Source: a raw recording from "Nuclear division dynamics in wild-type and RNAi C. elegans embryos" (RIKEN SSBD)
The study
A collection of 3D time-lapse recordings of early C. elegans embryos, either wild type (N2) or with one gene silenced by RNAi, made to measure nuclear division dynamics. This is one recording of many, and nobody chose it for what it shows, so it may be uneventful.

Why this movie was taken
It is one of at least three recordings in the record of embryos after RNAi of gop-2 (C34E10.2); wild-type embryos were filmed the same way. Imaging is label-free DIC, so there is no fluorescent marker and grey levels show optical relief, not the amount of any molecule. The six panels are six focal planes of the same embryo, 3.5 µm apart, in reading order, so a nucleus can pass from one panel to the next. Scale is 0.158 µm per pixel by the caption; frames were shrunk, so this may not hold for the displayed pixels. There are 166 frames, 40 s apart, from 0 to 110.0 min; time since fertilisation is not recorded. Anterior is not marked. Each frame was divided by its median brightness, so overall brightness changes are not meaningful. 127 frames are missing and black, leaving about 39 usable, so events can fall in gaps. How well the silencing worked is not stated.

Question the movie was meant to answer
When and where do nuclei divide in an early embryo after gop-2 RNAi, and does this differ from wild type?

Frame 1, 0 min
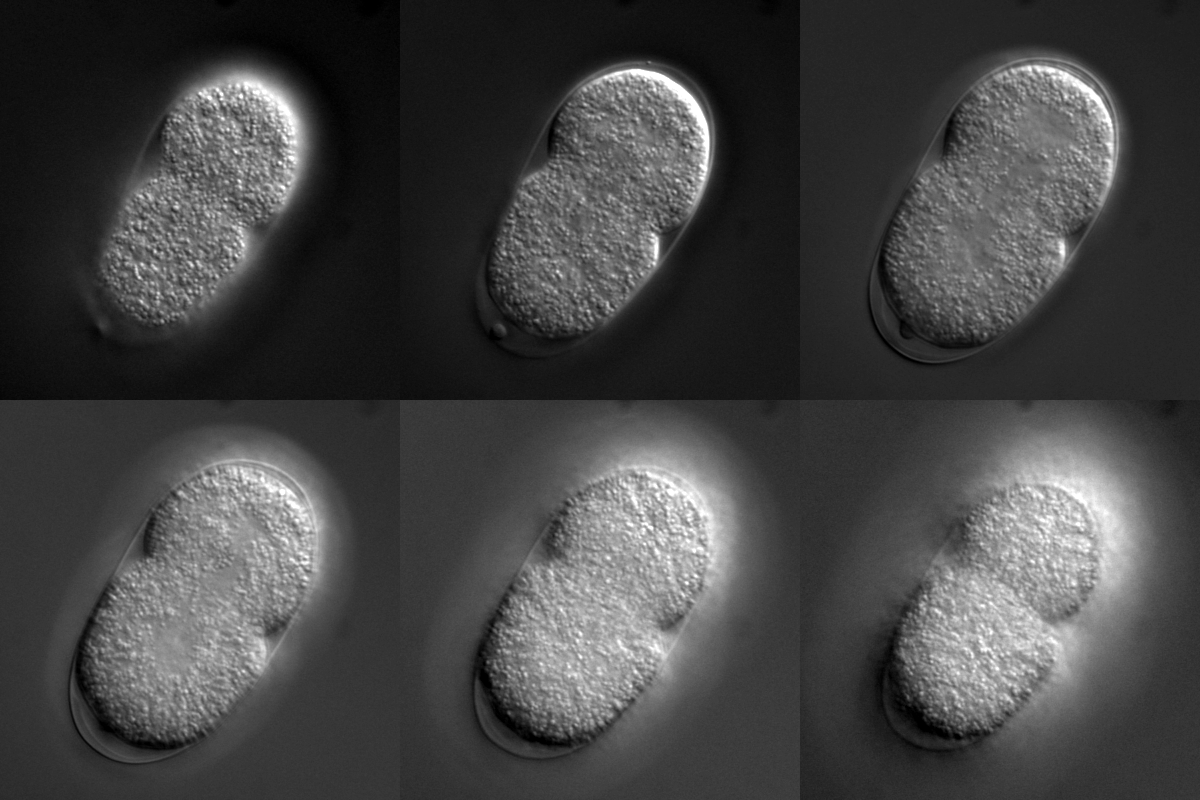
The embryo is finishing its first division, with the one-cell zygote (P0) being pinched in two inside its eggshell. In normal C. elegans development, PAR polarity and cortical pulling forces set the spindle off centre. An actomyosin ring then splits P0 into a larger anterior AB cell and a smaller posterior P1 cell; AB usually divides about two minutes before P1. Yolk granules and other organelles give the cytoplasm its DIC texture, while nuclei and spindle asters exclude them and look smooth.

Here the furrow has cut in from both sides. A boundary crosses the embryo near one outer plane, but none is clear in the middle planes, so cytokinesis is probably incomplete there. Each half holds a smooth, ill-defined clearing without a crisp round nucleus, which fits late anaphase or telophase asters, before nuclei have visibly re-formed. The larger half lies beside a small body in the eggshell gap, probably a polar body. Together these suggest that this half is AB and its end anterior.

The experiment asks whether depleting gop-2, a gene named for its place in the gro-1 operon, changes when and where nuclei divide. So far the division looks normally asymmetric, but knockdown strength is unknown and earlier steps were not filmed.

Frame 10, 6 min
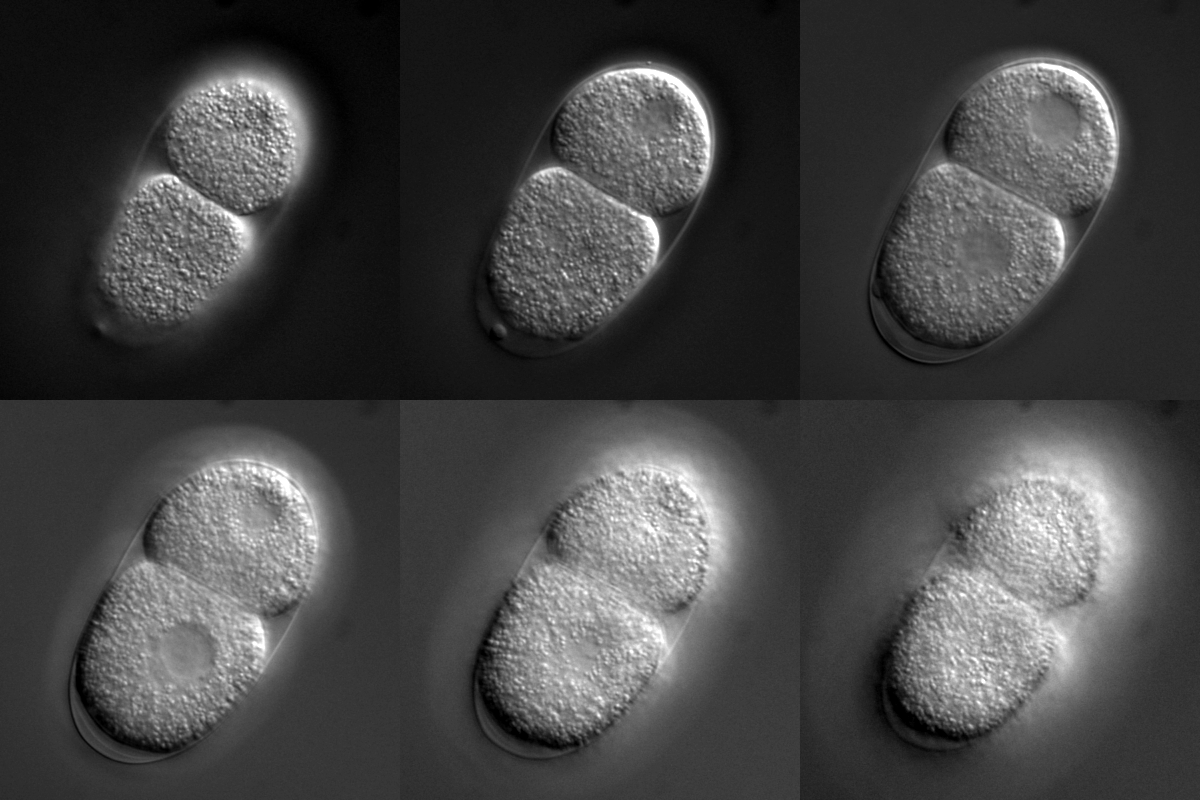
The embryo has completed its first cytokinesis and is now in the two-cell stage, with both daughters between mitoses. Continuous membrane separates the larger AB from the smaller P1, and the cells press together along a broad, nearly flat contact, as expected once the actomyosin ring has closed and the cells adhere.

The vague clearings of telophase have become one round, smooth nucleus per cell, so nuclear envelopes have re-formed around the segregated chromosomes and the nuclei have probably swelled by importing protein. They are probably replicating DNA or approaching prophase; DIC cannot distinguish these well. AB's nucleus is near the cell centre, while P1's lies away from AB and about one focal plane higher. In wild-type P1, the nucleus and centrosomes later move toward AB and rotate, aligning the spindle lengthwise; that shift is not evident yet.

The single nuclei argue against gross segregation failure here, but the first AB–P1 timing difference remains to be seen.

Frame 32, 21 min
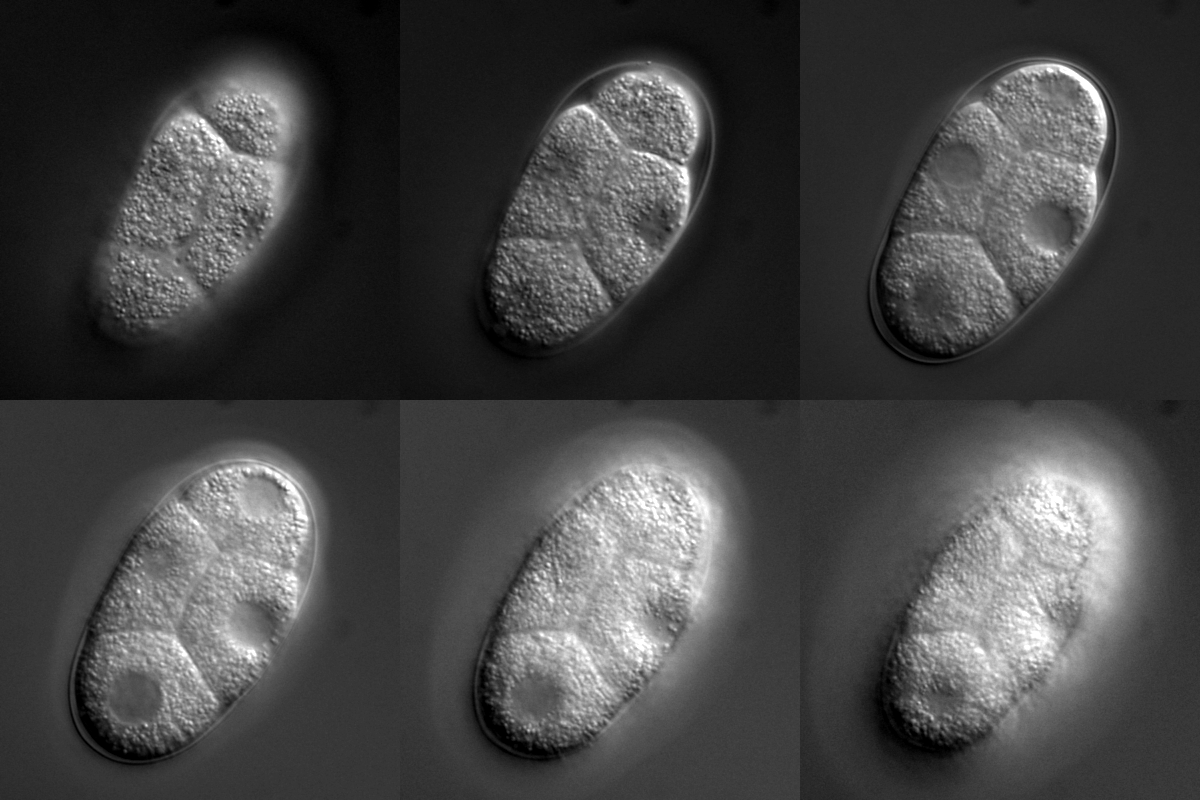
AB and P1 have both divided since the last frame, giving a four-cell embryo whose rhomboid arrangement matches wild type. ABa fills the former AB end and the smallest cell, P2, the opposite end, supporting the axis assigned earlier. ABp and EMS lie side by side between them and keep ABa and P2 apart. In normal embryos AB divides crosswise and the eggshell skews its spindle, while P1's spindle rotates lengthwise; this layout suggests both orientations were roughly right, although neither spindle was seen.

Each cell has a single smooth nucleus, so nuclear envelopes have re-formed and all four appear to be between mitoses. ABa and one middle cell have larger, crisper nuclei than the other two. The larger pair are probably the AB daughters, born earlier and with longer to swell, making that middle cell ABp and the other EMS.

That would fit AB dividing before P1, but the gap hides the actual lag. Two divisions within 15 minutes show no gross arrest after gop-2 RNAi.

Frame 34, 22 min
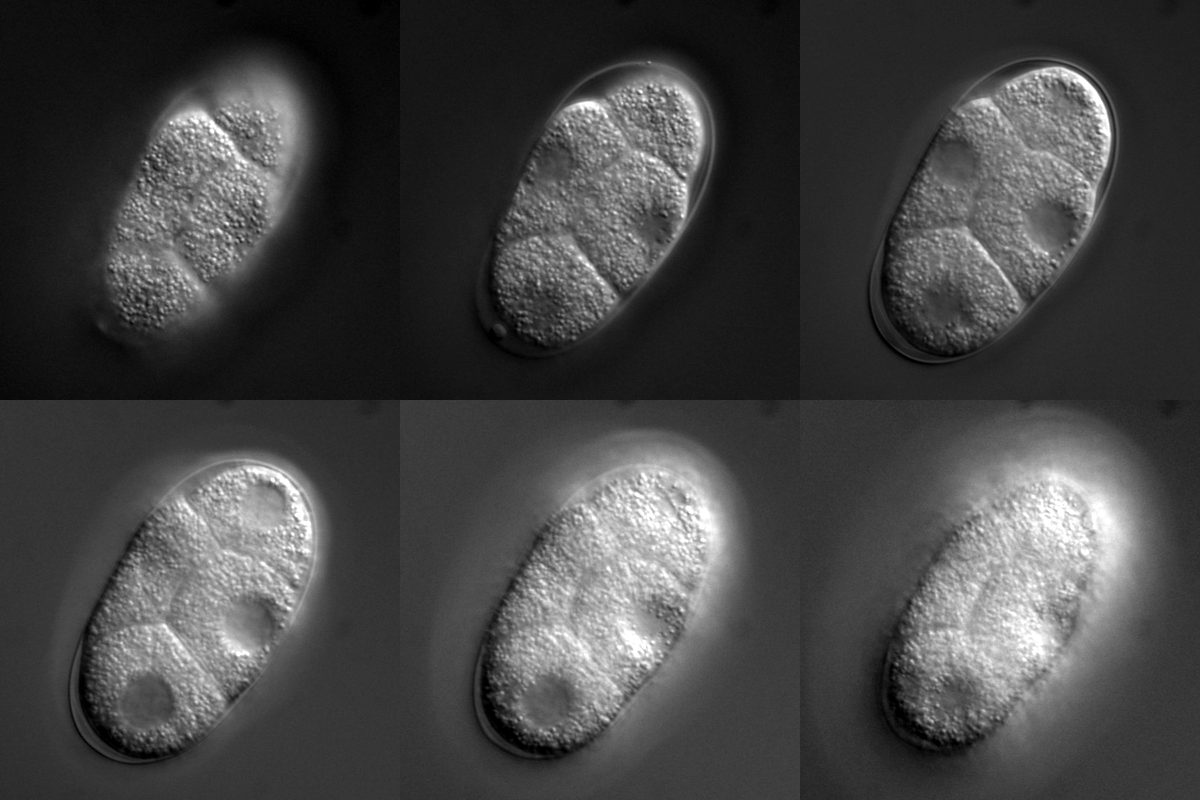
The four cells are still between mitoses, with one rounded, intact nucleus each, so the second-round nuclei have not yet entered visible division. The nucleus of the probable EMS cell now shows in the next focal plane up and has faded from the plane below, a shift of probably a few micrometres. Microtubule-based centring or a slight roll of the cell could both cause this. P2's nucleus remains clear and may have swollen slightly, as expected with continued import.

The cells are also resettling against each other. ABa has drawn back from the anterior eggshell, opening a wider gap where a small round body, probably the polar body, is now visible, while the notch between P2 and the probable ABp has partly filled. ABa's inner face has become more peaked. Cortical tension and adhesion probably drive this adjustment, with the eggshell confining the cells. It preserves the rhomboid contacts, which in normal embryos allow P2 to signal to ABp and EMS.

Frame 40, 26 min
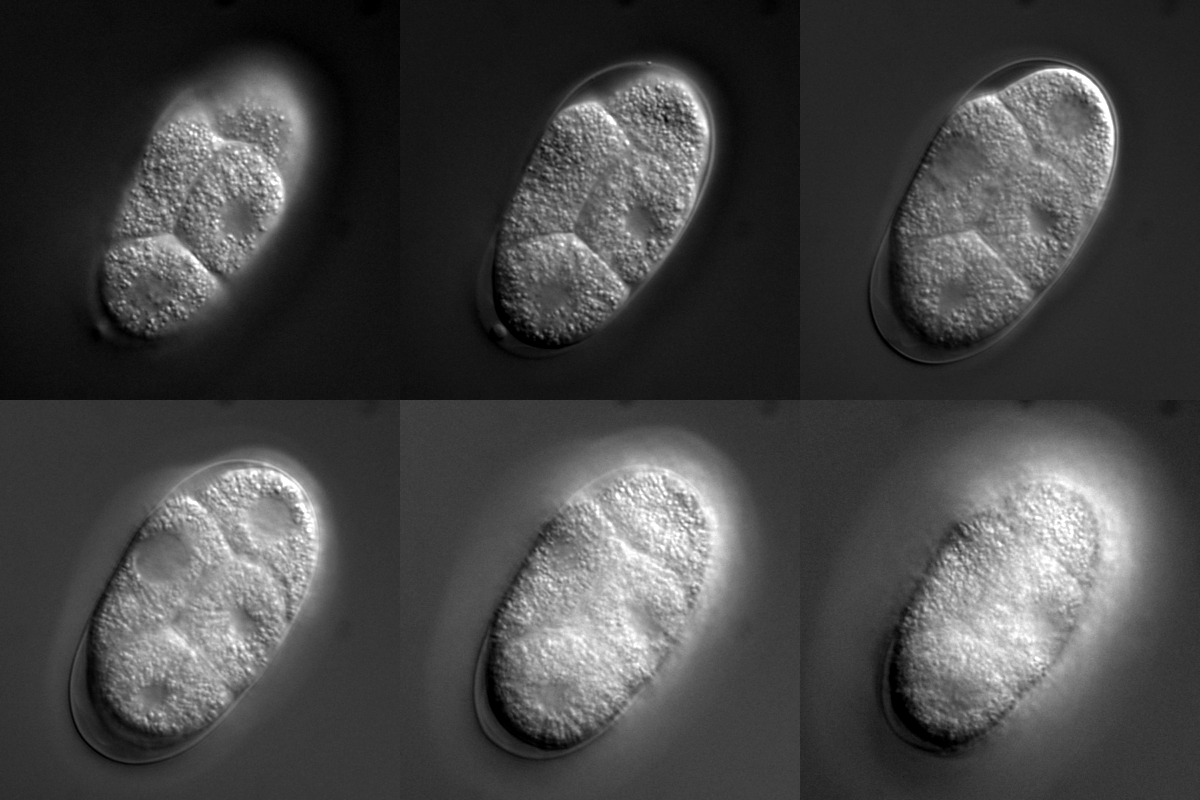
The two AB daughters have entered mitosis together while EMS and P2 remain between divisions or in early prophase. ABa and ABp still had recognisable nuclei at 24 min. By 26 min no plane shows a round nucleus in either cell, only small, ill-defined clearings, so their envelopes have probably broken down and spindles are assembling in yolk-free cytoplasm. EMS and P2 keep large, sharply outlined nuclei, and P2's appears swollen. In wild type, the AB daughters also lead, reflecting their faster cell cycle. This supports the ABp and EMS identities assigned earlier and shows that this order persists after gop-2 RNAi.

The clearings recur across several planes, suggesting spindles tilted along the viewing depth, though neither is resolved and no furrow is visible. ABa and ABp bulge into the first plane with rounder outlines, while EMS's nucleus lies deeper. Mitotic cortical stiffening probably rounds the cells, perhaps combined with a slight roll inside the eggshell, from which ABa has withdrawn further.

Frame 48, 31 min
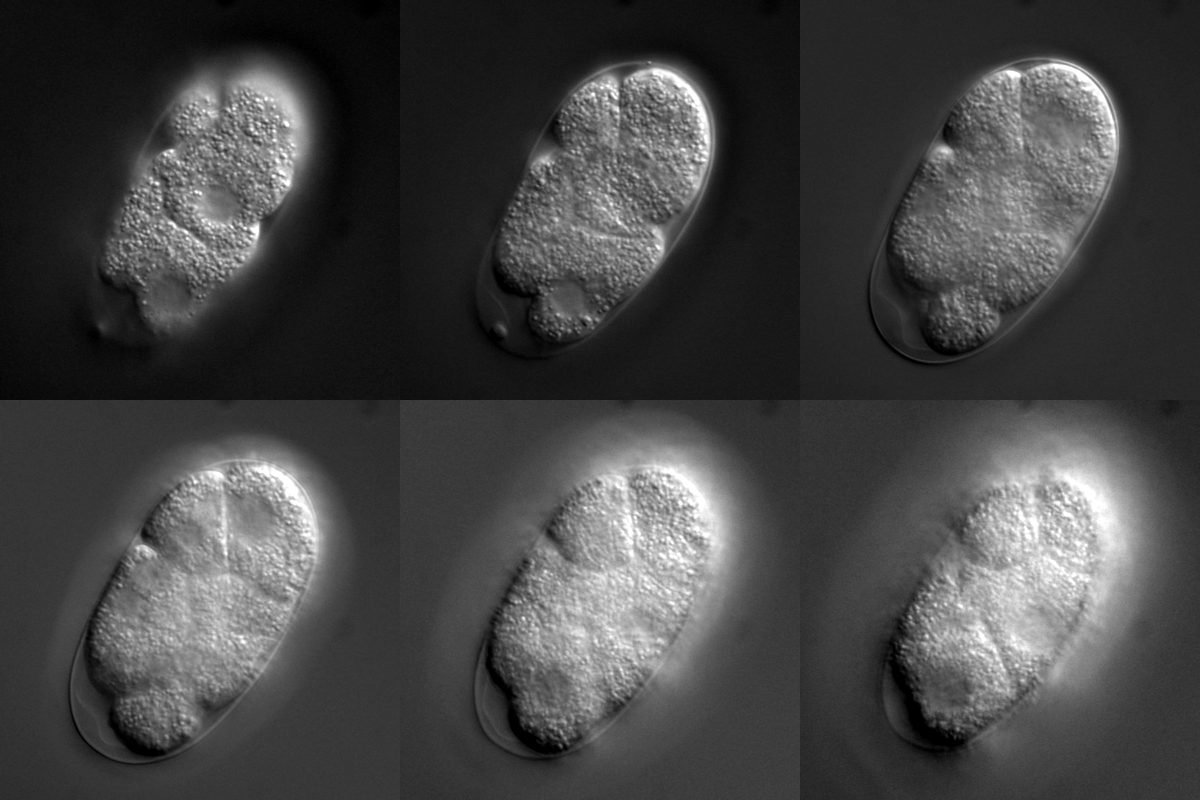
The AB daughters have finished mitosis and cytokinesis. ABa has given one daughter at the anterior tip with a round nucleus in the upper two planes, and a deeper neighbour with a nucleus in the lowest. This supports the spindle tilt inferred earlier. One ABp daughter shows a crisp nucleus in the first plane; its presumed sister lies deeper, without a clear nucleus. Envelopes therefore re-formed within about five minutes.

EMS has probably followed. Its sharply outlined nucleus is gone, and a new notch indents the flank it occupied, with vague clearings on either side, suggesting telophase separation into MS and, next to P2, E. A displaced, undivided EMS remains possible because the internal boundary is unclear. P2's nucleus has also blurred into a clearing without a furrow, so it may be in mitosis.

The order AB daughters, EMS, then P2 would match wild type after gop-2 RNAi. The new cells are rounded, deepening the clefts between them and pressing P2 sideways along a straight contact.

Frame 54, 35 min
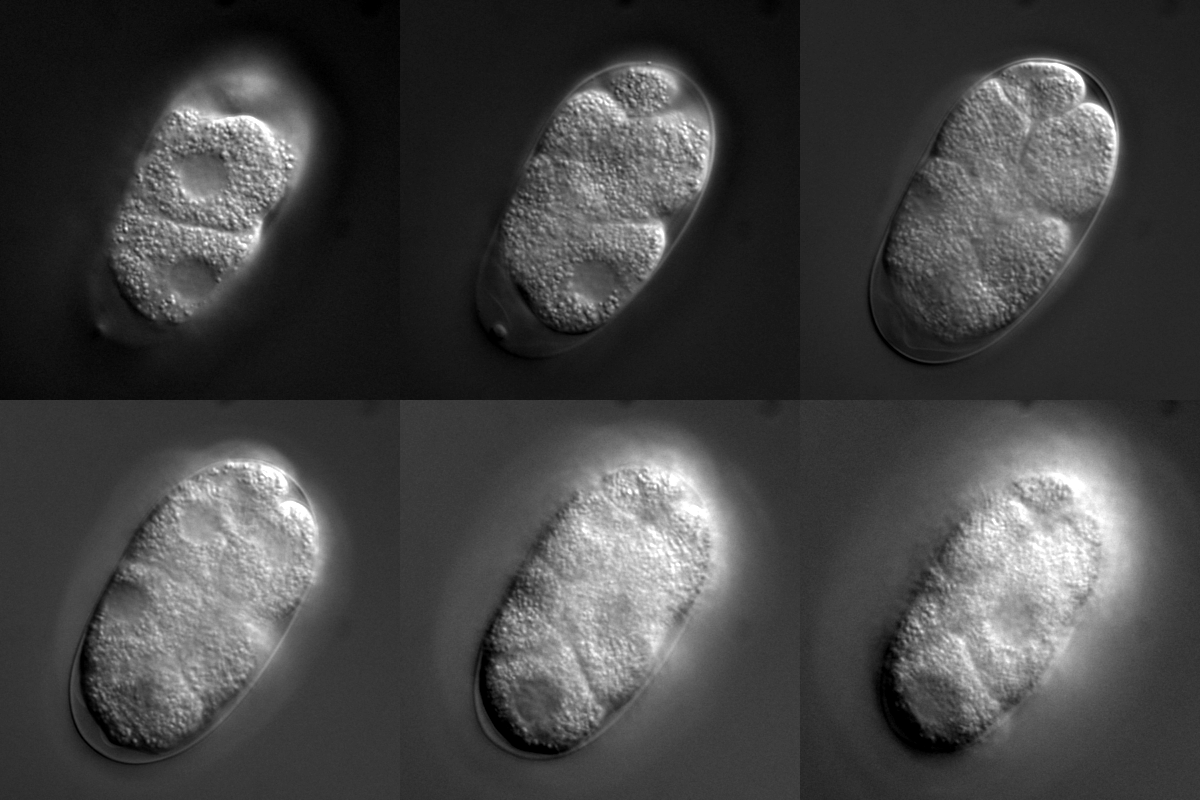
The embryo has probably reached the eight-cell stage, because P2 has divided and the nuclei of the earlier-dividing cells have re-formed. The posterior mass that held P2 is now a small cell wedged at the posterior tip and a larger one on the ABp side, with a continuous membrane between them. The small cell, which touches the presumed E, is probably the germline daughter P3, and the larger one C. P2 normally divides unequally, so this asymmetry appears to survive gop-2 RNAi, although neither new nucleus is clear.

The presumed E and MS now hold separate smooth clearings in the fourth plane, favouring a completed EMS division over the displaced EMS I left open. The deeper ABp daughter now shows a nucleus, while nuclei in the other AB daughters look larger, consistent with interphase import. The anterior cleft has closed as the ABa daughters spread against their neighbours, probably because mitotic cortical tension has relaxed. The order still matches wild type, but the exact lags remain hidden.

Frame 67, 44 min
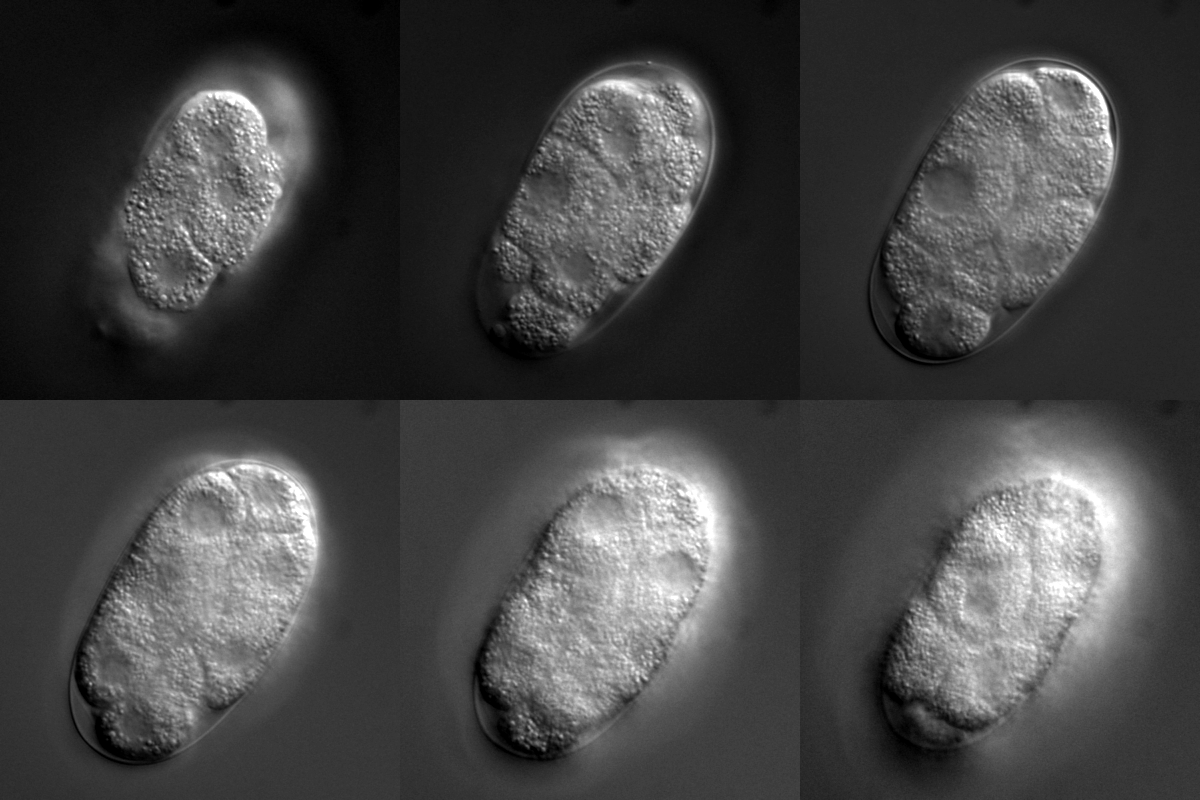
The AB lineage has probably completed another mitosis, taking the embryo toward a roughly 12-cell stage, though the divisions themselves fell in the gap. The large daughters of ABp and ABa that dominated the first plane, each with one broad nucleus, are gone, replaced by smaller cells with smaller nuclei or clearings. At the anterior, ABa descendants now form several separate units, including a nucleated cell bulging into the eggshell gap and a small profile beside it. With no growth between cleavages, each round divides existing cytoplasm, which explains the shrinking cells. Round nuclei at several depths suggest that many envelopes have already re-formed.

The small posterior cell, probably P3, remains distinct and now has a pale nucleus, while nuclei also mark the presumed C region and E's flank. I see no sure evidence that these cells have divided. AB descendants leading and P3 lagging would match wild-type asynchrony, so gop-2 RNAi still shows no gross arrest, but small delays cannot be excluded.

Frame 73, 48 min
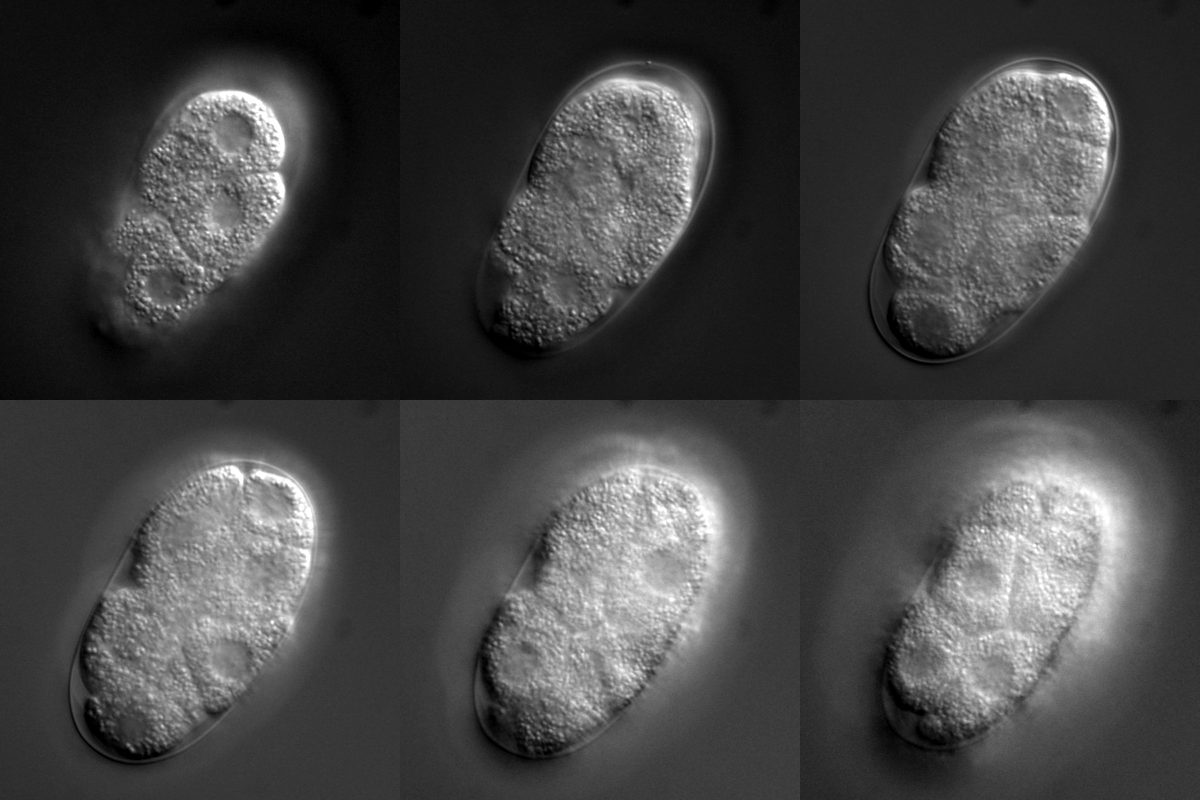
The presumed MS and E cells have entered mitosis together, while most AB-lineage nuclei are rebuilding after their recent division. MS, along one flank, still had a large nucleus in the third plane at 45 min. E, next to P3 at the posterior, had a crisp one in the fourth. By 48 min the E nucleus has become a broad, ill-defined clearing with no round counterpart in the planes above or below, and the MS nucleus has gone from its planes. Envelope breakdown therefore fits better than a depth shift. In wild type, MS and E likewise divide close together after the AB round, which supports both identities.

In the first plane, the vague clearings of 44 min have become three crisp, round nuclei, as expected when nuclei swell by import. The two nearest the posterior lie in rounded cells with a deepening cleft between them. A sharp notch has also opened along the MS and E flank. It could be a furrow or a cleft between rounding cells. A deep anterior nucleus is now a plane lower, so that change is probably displacement.

P3 remains undivided with a pale nucleus, so asynchrony persists after gop-2 RNAi.

